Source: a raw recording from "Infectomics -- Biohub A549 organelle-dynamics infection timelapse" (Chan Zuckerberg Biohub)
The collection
Live A549 human lung adenocarcinoma cells carrying fluorescent reporters were filmed over time on Mantis, a combined label-free and light-sheet microscope, in three conditions: uninfected, dengue virus (MOI 5) and Zika virus (MOI 5), with 81 fields each. Seeding density is given as 200,000 cells.

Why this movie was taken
It is one of the dengue fields (well B3), not selected for what it shows, so it may be uneventful. Left panel: fluorescence, green = CAAX-mScarlet (plasma membrane), magenta = H2B-IFP (nucleus). Right panel: label-free phase of the same field, a single plane. There are 11 frames, 120 min apart, from 5 h to 25 h after infection (taking the archive's 'hours post perturbation' as the first frame); 0.260 µm per pixel. Limits: no channel reports which cells are infected; the fluorescence is a projection that may not span the cells' whole depth, shown with gamma 0.7, and the brightest parts can saturate. Contrast is fixed; bleaching, drift and focus are uncorrected. Fields of one well can overlap, so they are not independent replicates.

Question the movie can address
What, if anything, happens to the shape, membrane, nuclei and number of cells in a dengue-exposed culture over this period, and how does it compare with the uninfected and Zika fields?

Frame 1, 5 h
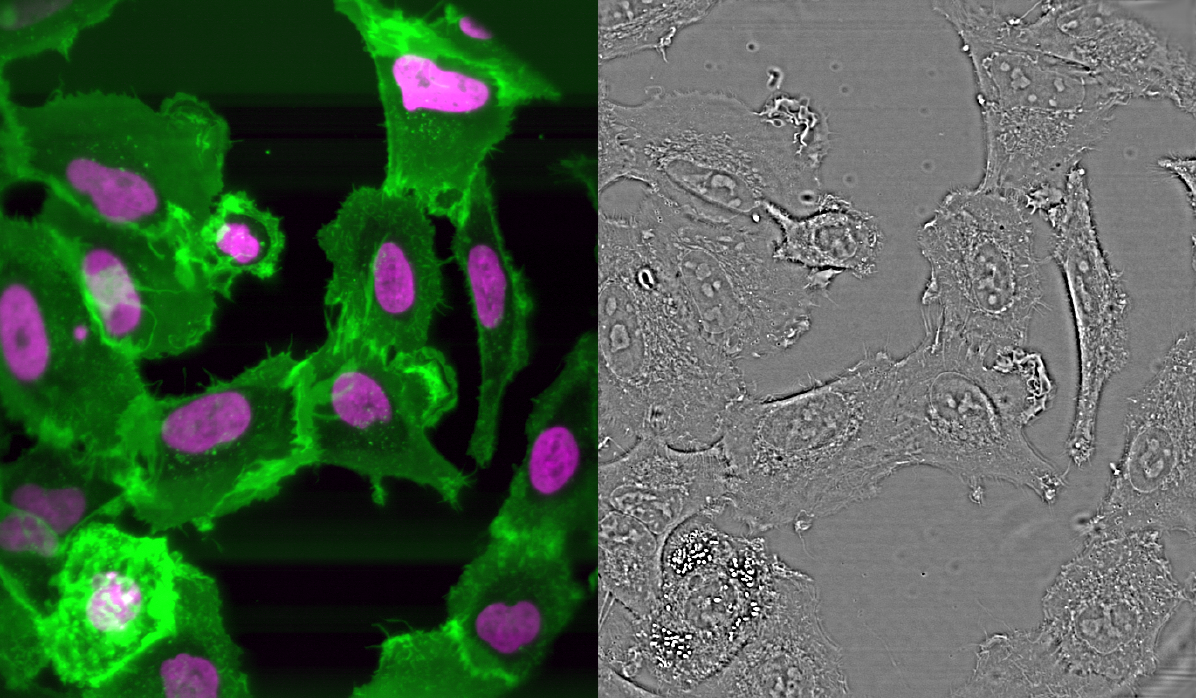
These A549 cells, an epithelial line from a lung adenocarcinoma, crawl, divide and join into a patchy sheet. CAAX-mScarlet is anchored by a lipid tail to the inner face of the plasma membrane, so it outlines protrusions and contacts, and some of it sits on internal vesicles. H2B-IFP marks chromatin. In other work, dengue enters by endocytosis, fuses in acidified endosomes and replicates on remodelled ER, with progeny usually appearing after roughly half a day or more. The movie therefore asks whether that mostly hidden, cytoplasmic programme alters cell shape, membrane, nuclei or survival.

At 5 h most cells look healthy and adherent. They are spread thin, with fine filopodia or retraction fibres at their free edges, folded ruffles on a few, and bright membrane overlaps where neighbours meet. CAAX puncta near nuclei fit normal endosomal or Golgi traffic. Nuclei are mostly smooth ovals with nucleoli visible in phase, and none shows mitotic chromosomes.

Two cells differ: a small, contracted one with a compact, bright nucleus, and one packed with highly refractile granules, with intense membrane signal over its nucleus. Both are probably stressed or dying, but this early, plating or handling could explain them as well as virus. A small chromatin body beside one nucleus may be a micronucleus.

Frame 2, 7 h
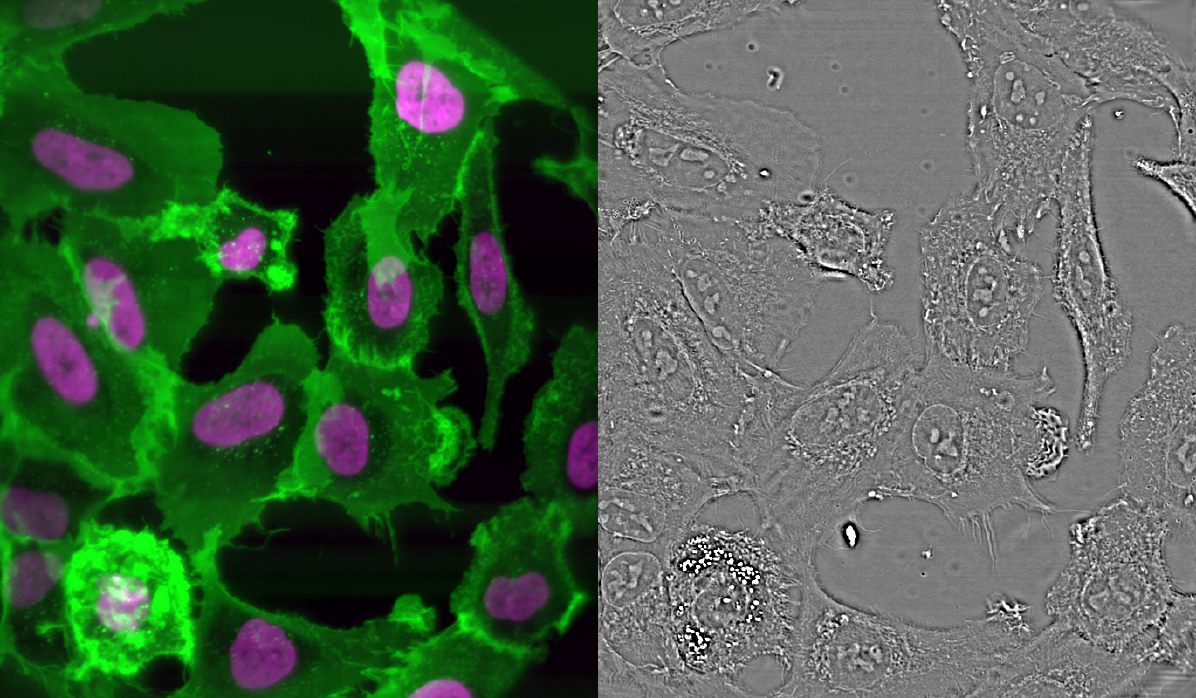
The cells are mainly migrating and closing gaps, with no sign yet of a shared injury. The central cell has pushed a broad, smooth lobe into the open space above it, probably by actin-driven lamellipodial growth, and its opposite edge now approaches the cells below. Thin branched strands at its margin look like retraction fibres, left where adhesions let go. The large upper-left cell has lost its folded ruffle and has a flat edge, while its neighbours still ruffle, so ruffling comes and goes cell by cell.

The small contracted cell has spread somewhat, with new pointed extensions and a less condensed nucleus, so my earlier reading of it as probably dying now looks doubtful. The granular cell keeps its refractile granules and intense, lumpy CAAX signal, and its nucleus is not fragmented. It is persistently abnormal, but not visibly disintegrating. The probable micronucleus now sits against the upper nucleus. No cell is in mitosis, and nothing here points specifically to dengue.

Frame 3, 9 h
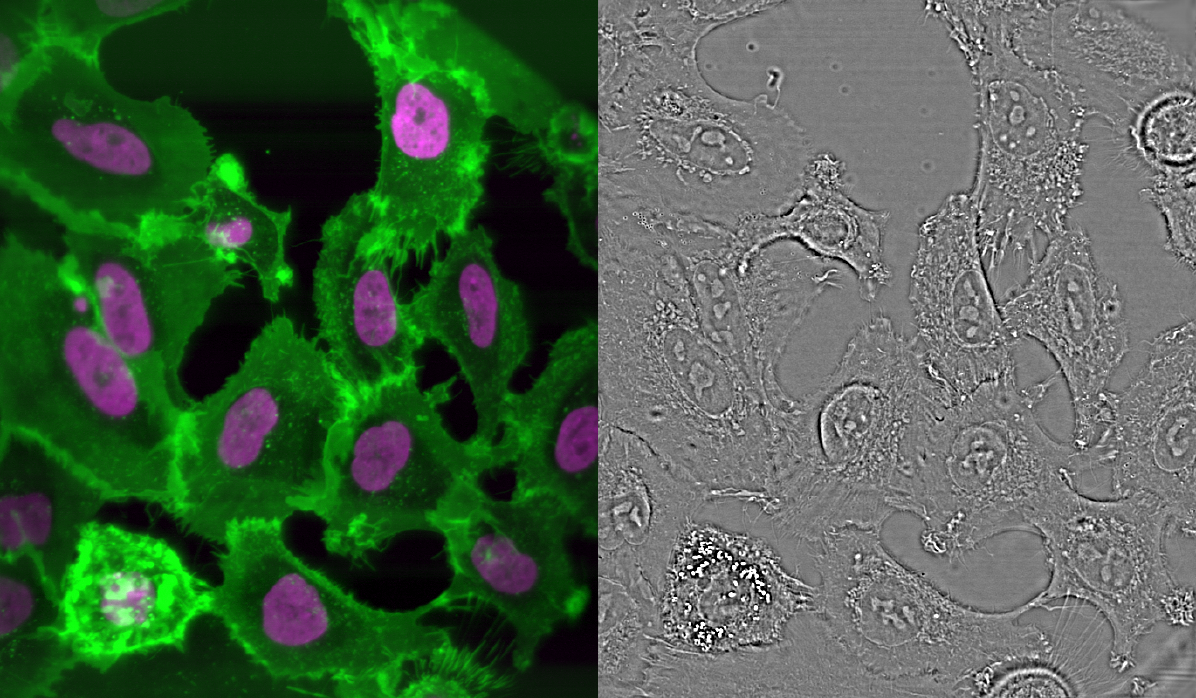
The sheet is still knitting together through migration and contact remodelling. The lower cell has advanced until its spiky front meets the central pair, narrowing the gap between them. The spindle-shaped cell has pulled in its long tail and broadened, probably as rear adhesions released. The membrane overlap above one nucleus has withdrawn, leaving fibres between the two neighbours. The folded ruffle on the right-hand central cell is gone, and a smaller tuft now faces the gap below.

Two cells at the field edges have rounded up, with fine fibres radiating to the substrate, which fits mitotic rounding that leaves retraction fibres anchored. The right-edge cell holds a row of small, bright H2B specks instead of a nucleus. They are probably condensed chromosomes, lying mostly outside the imaged depth. The bottom-edge cell shows no chromatin, so detachment or stress remains possible there.

The small cell is still contracted, with slender arms and a new bulbous protrusion, so its recovery at 7 h was limited. The granular cell has become more angular and is gaining contacts while its granules persist, so it remains adherent and motile. No change is shared across the field.

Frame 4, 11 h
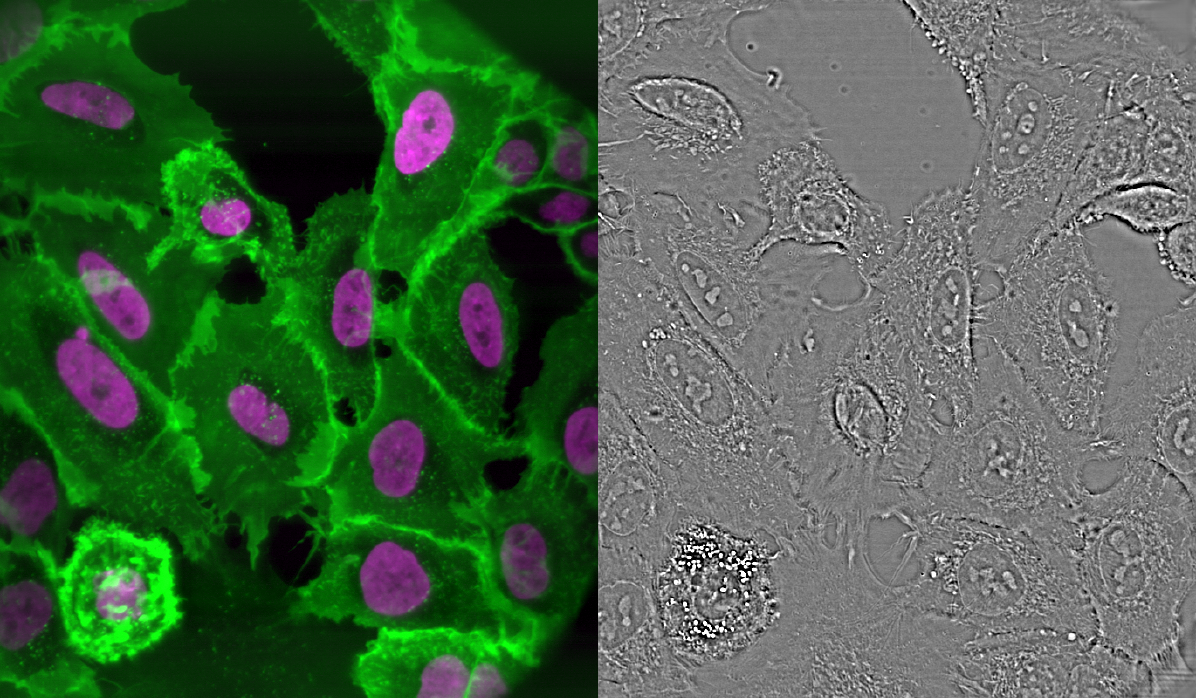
The culture is still proliferating. The rounded cell at the bottom edge has been replaced by a bright-bordered, respread area with two neighbouring nuclei, and several small nuclei now sit close together where the right-edge cell had rounded. This supports mitotic rounding over detachment at 9 h, although division itself fell between frames and some right-edge nuclei may have migrated in.

The sheet is also sealing. The lower cell has crawled right and closed most of the gap beneath the central pair, and ragged overlaps have become narrow, continuous CAAX seams, probably maturing cell-cell contacts. The left central cell's H2B has a new notch with puncta beside it, but in phase the nuclear rim runs smoothly past the notch over a creased surface. The nucleus is therefore probably folded or partly outside the imaged depth rather than truly indented. Its lower edge ends in spiky strands.

The small cell has spread into a broad, ruffled shape and lost its bulb, so its recovery is stronger than I judged at 9 h. The granular cell has rounded again, its granules intact. The probable micronucleus now touches the lower nucleus. No field-wide injury is visible.

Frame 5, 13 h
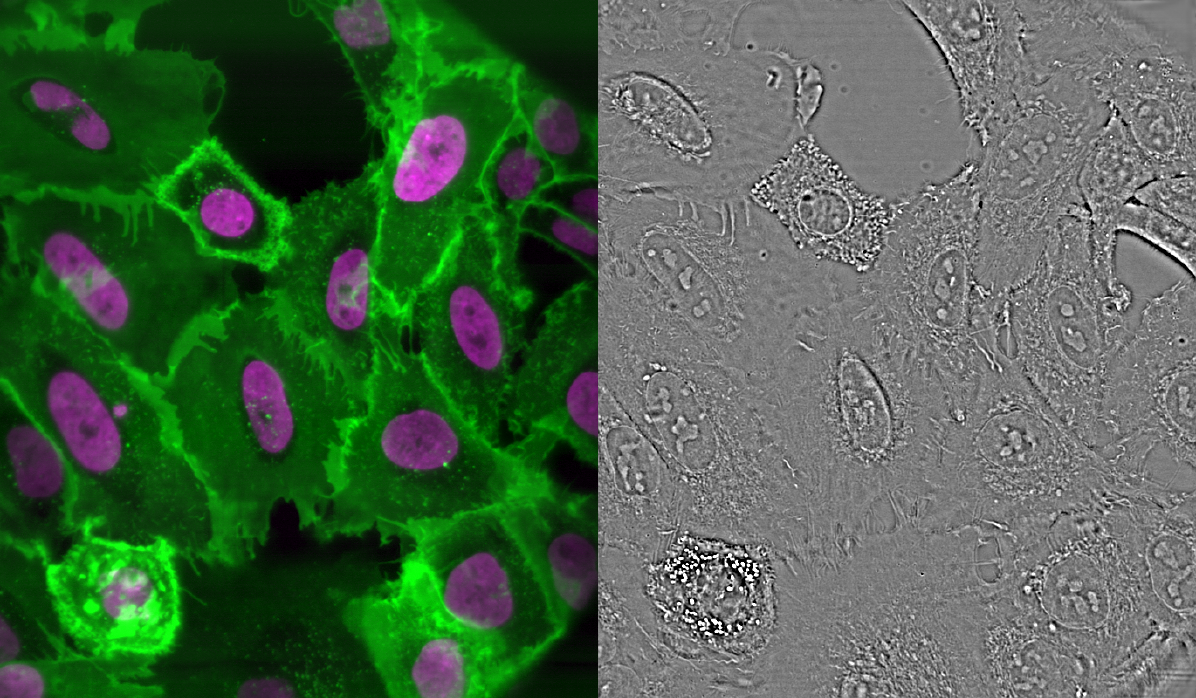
The sheet keeps sealing as its cells migrate and trade contacts. The small gaps around the central pair have mostly closed, and the lower cell has shifted right, leaving a thick, CAAX-rich overlap beside it. The left central cell has widened along its ragged lower edge. Its H2B now fills a smooth oval, matching the nuclear rim in phase, so the notch at 11 h was not lasting nuclear damage.

The small cell has withdrawn its ruffles and become compact and angular, with dense granules in phase. Its nucleus is round and smooth and has enlarged to about 150 µm² from about 100 µm² at 5 h, so it may be stressed or simply less spread, but shows no apoptotic condensation. The granular cell has regained corners and remains attached.

The upper-left cell's H2B appears two-lobed while phase shows one whole oval, so incomplete depth coverage may mimic division. The probable micronucleus now lies clear of the lower nucleus on its other side, strengthening the case for a separate body. Dengue progeny could be emerging by now, but no shared cytopathic change is visible.

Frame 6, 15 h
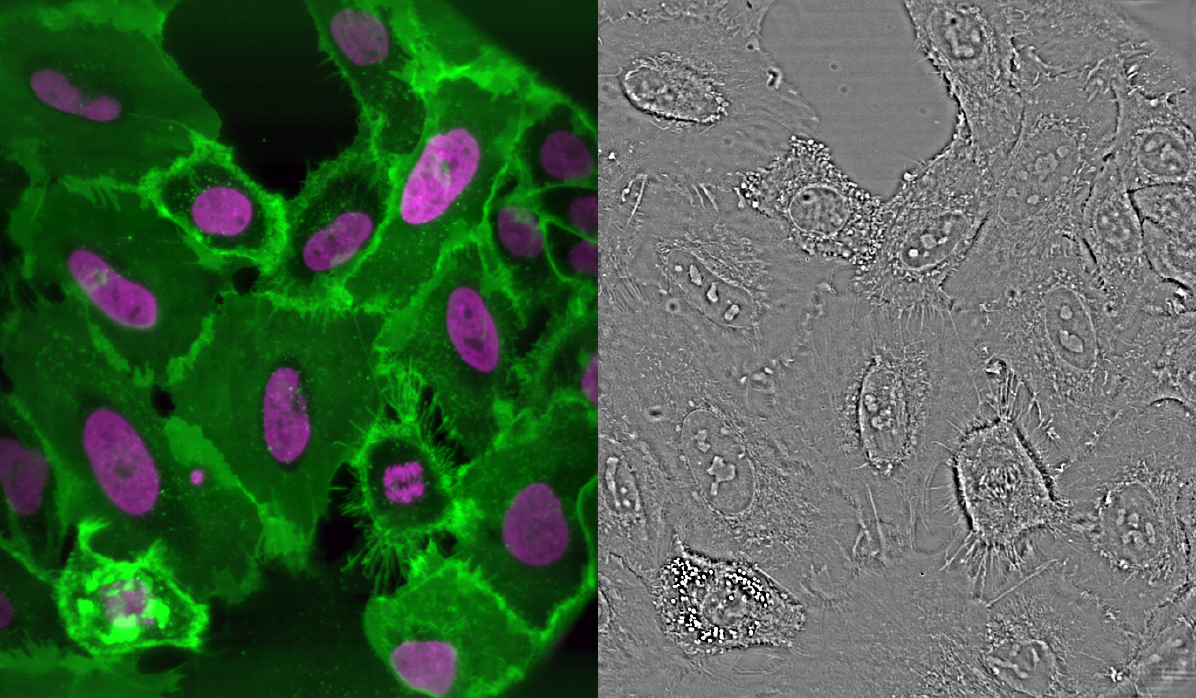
One cell is now dividing, caught directly by its chromosomes. The right-hand neighbour of the left central cell had a smooth interphase nucleus at 13 h; its H2B now forms two close, parallel plates with chromosome arms trailing between them, which fits early anaphase. It therefore entered mitosis and began separating its sister chromatids within two hours. Its body has contracted, opening gaps around it, while dense CAAX-marked retraction fibres still tether it to its former footprint, probably to guide respreading. Its spindle evidently still works, but its infection status is unknown.

Nearby, an upper central cell has migrated toward the small cell, closing the gap between them. The small cell stays compact and granular with an intact nucleus. The granular cell has stretched into a point, keeping its CAAX-rich clumps. The probable micronucleus now lies well away from its presumed parent nucleus, so an engulfed chromatin fragment is also possible. No shared cytopathic change is visible.

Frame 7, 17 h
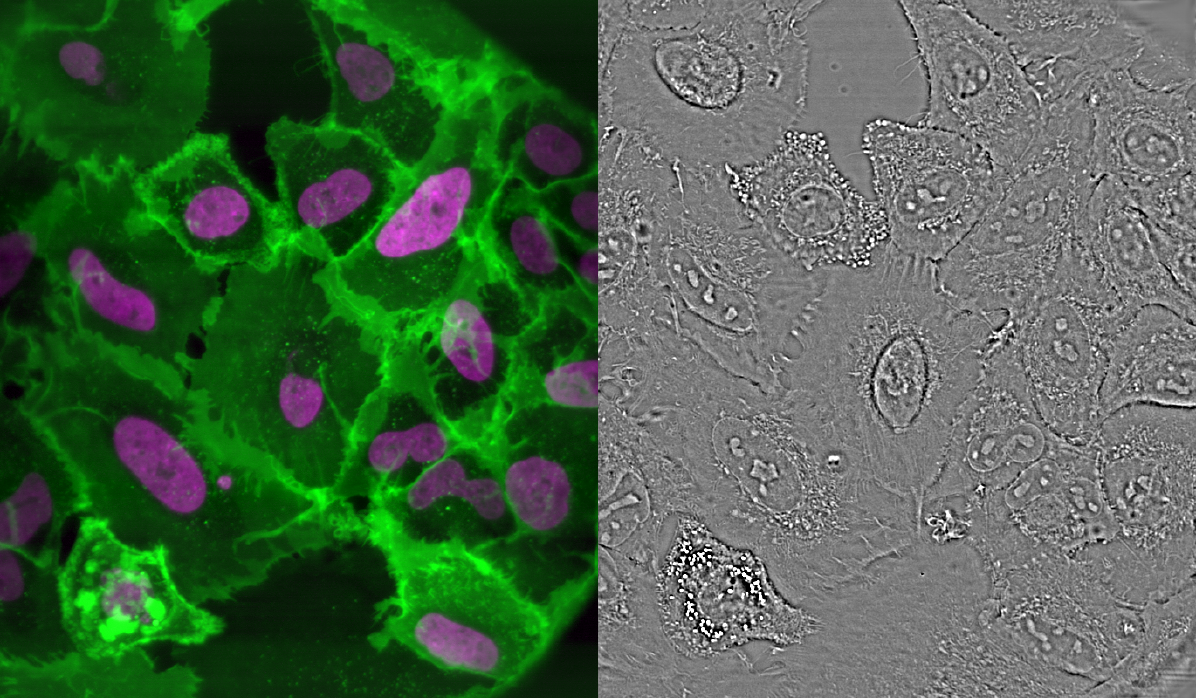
The dividing cell has finished separating its chromosomes and rebuilt interphase nuclei, confirming the anaphase seen at 15 h. Two paired nuclei now lie where its chromatid plates were, with nucleoli visible again in phase. Both are lobed, one bean-shaped and the other deeply bent with a narrow waist, and their phase rims follow the same outlines, so the shapes are real. Young nuclei are often irregular after reassembly, so this alone does not indicate damage, though imperfect segregation remains possible. The daughters have flattened and closed most of the surrounding gaps, and CAAX-rich seams and overlaps replace the retraction fibres. A tangled membrane clump below them is probably leftover fibres or debris.

The left central cell's H2B covers only part of the whole oval nucleus seen in phase, so its chromatin is probably partly outside the imaged depth rather than lost.

The small cell now has coarse beads along its edge beside the upper central cell, but its nucleus is intact. The granular cell remains attached. No shared cytopathic change is visible.

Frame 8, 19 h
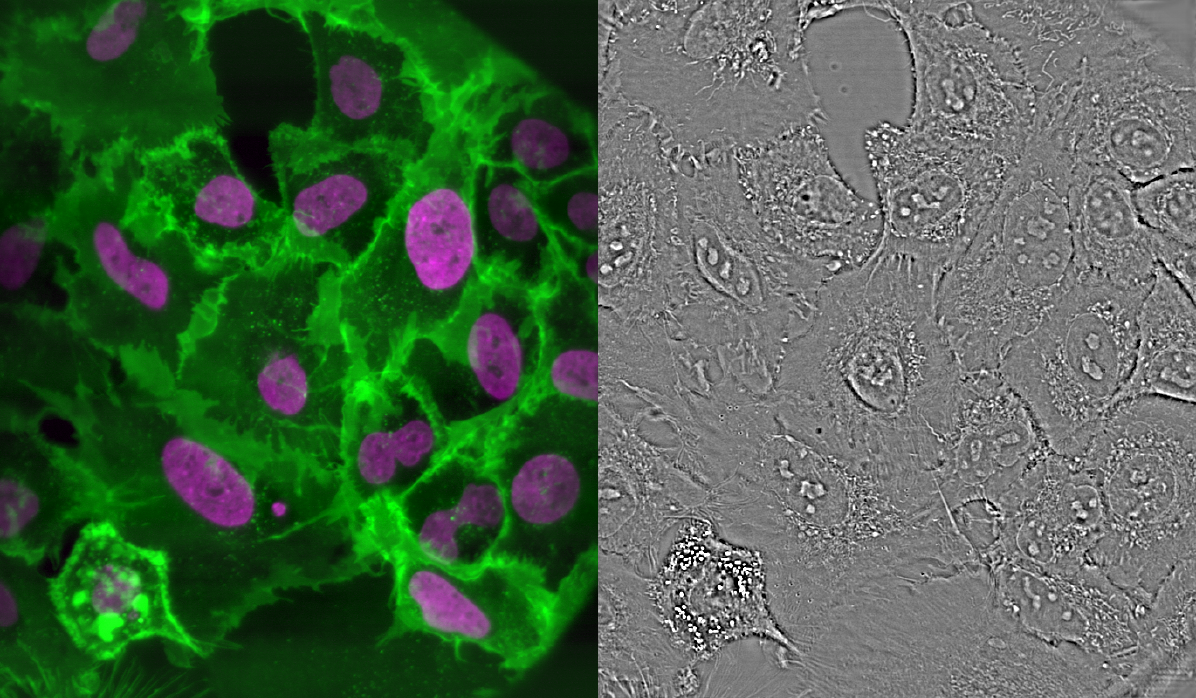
The recent daughters are moving apart and settling into the sheet, each still with one misshapen nucleus. The upper nucleus keeps a deep cleft between two lobes and the lower one a narrow waist, so the shape has outlasted my "young nucleus" explanation by two hours. Imperfect chromosome separation or deformation during reassembly now seems more likely, but neither is specific to dengue. The tangled membrane below them is gone, and a dense CAAX patch lies there instead.

The left central cell has sealed the slit beside its left neighbour with a membrane overlap. The probable micronucleus moved by about the same distance and direction as the large nucleus beside it, so they probably share one cell, although an engulfed fragment is not excluded.

The small cell has lost most of its coarse edge beads and kept an intact nucleus, so that change was reversible. The granular cell remains attached. No shared cytopathic change is visible.

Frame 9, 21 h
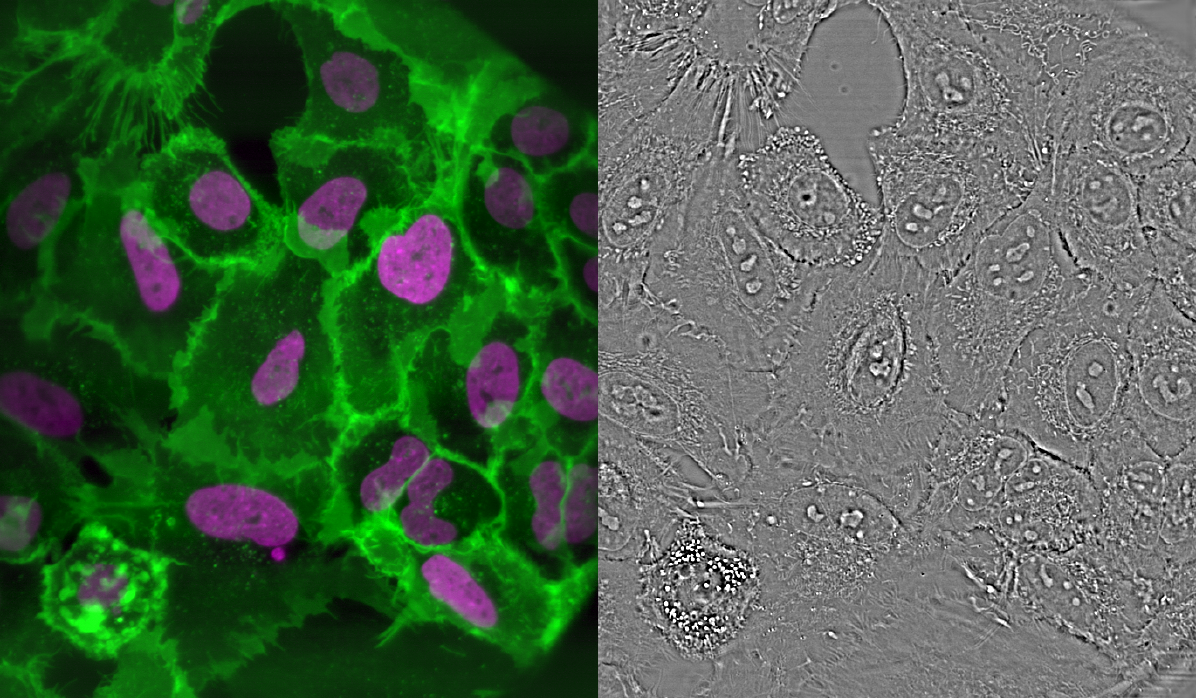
The recent daughters have moved back together, so their separation at 19 h was not sustained. Their nuclei lie side by side, with a fine CAAX seam between them that supports completed division. Both are still misshapen about six hours after anaphase: one is waisted, the other a deep C. CAAX puncta sit in the C's hollow, as they did at its notch at 19 h, so a centrosome, Golgi or recycling-endosome cluster may be indenting it, an alternative to faulty segregation.

At the right edge, two narrow parallel nuclei replace one large round nucleus, probably from another division between frames, though migration could also explain them. The upper-left cell's nucleus has shifted toward the field edge, leaving radial CAAX fibres, probably retraction fibres from its withdrawing margin.

The small cell's edge beads have returned, extending around more of its margin, but its nucleus is intact. The granular cell has lost its point and rounded, still granular. The probable micronucleus again touches the large nucleus. No shared cytopathic change is visible.

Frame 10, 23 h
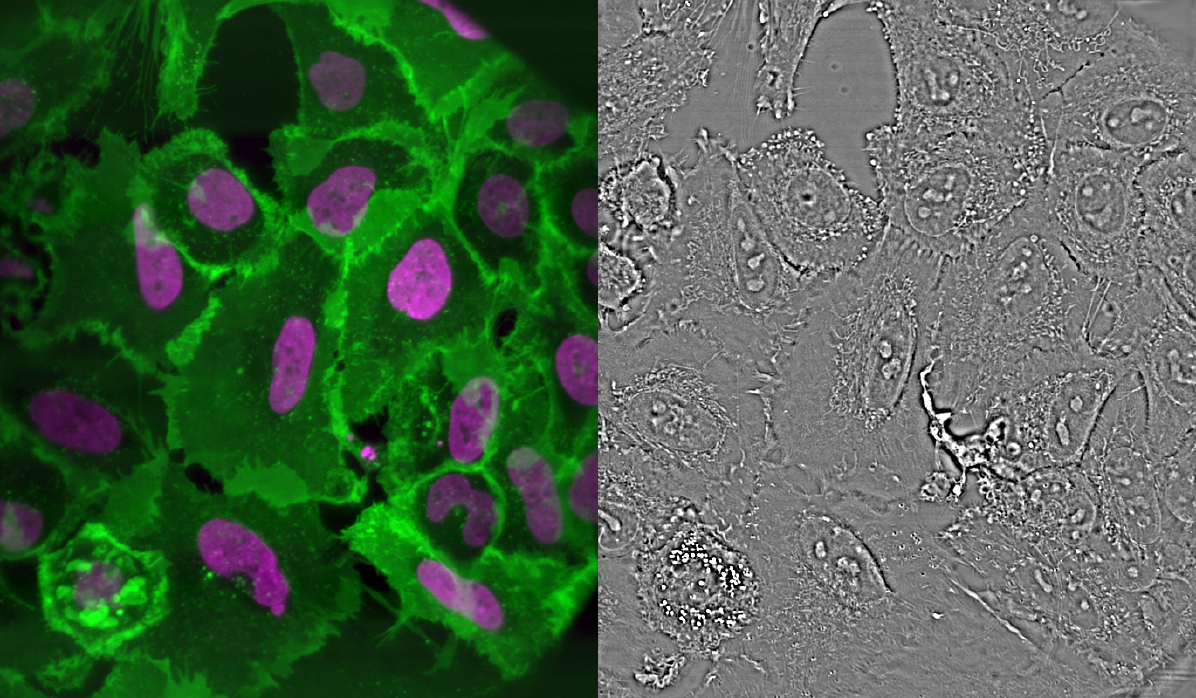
One of the recent daughters has probably died, the first convincing death in this field. Its waisted nucleus is gone, leaving a few compact H2B fragments and strongly refractile remnants beside newly opened gaps. This fits apoptosis, with chromatin condensing and the body breaking up within two hours. A fragment and CAAX-rich vesicles near the neighbouring nucleus may be engulfed debris. Its sister keeps a C-shaped, unfragmented nucleus, so that shape alone does not predict death. Faulty segregation could have killed the lost daughter, but so could dengue or other stress.

Proliferation continues beside it. At the left edge, a flat interphase cell has become two rounded bodies, each holding a compact, roughly parallel bar of H2B, about 16 µm apart. This is probably late anaphase or telophase, with some chromatin outside the imaged depth.

The large lower nucleus is now indented around CAAX puncta, and its probable micronucleus shows as a small knob against its tip. The granular cell has respread with its granules intact. Most neighbours remain attached, so injury is local.

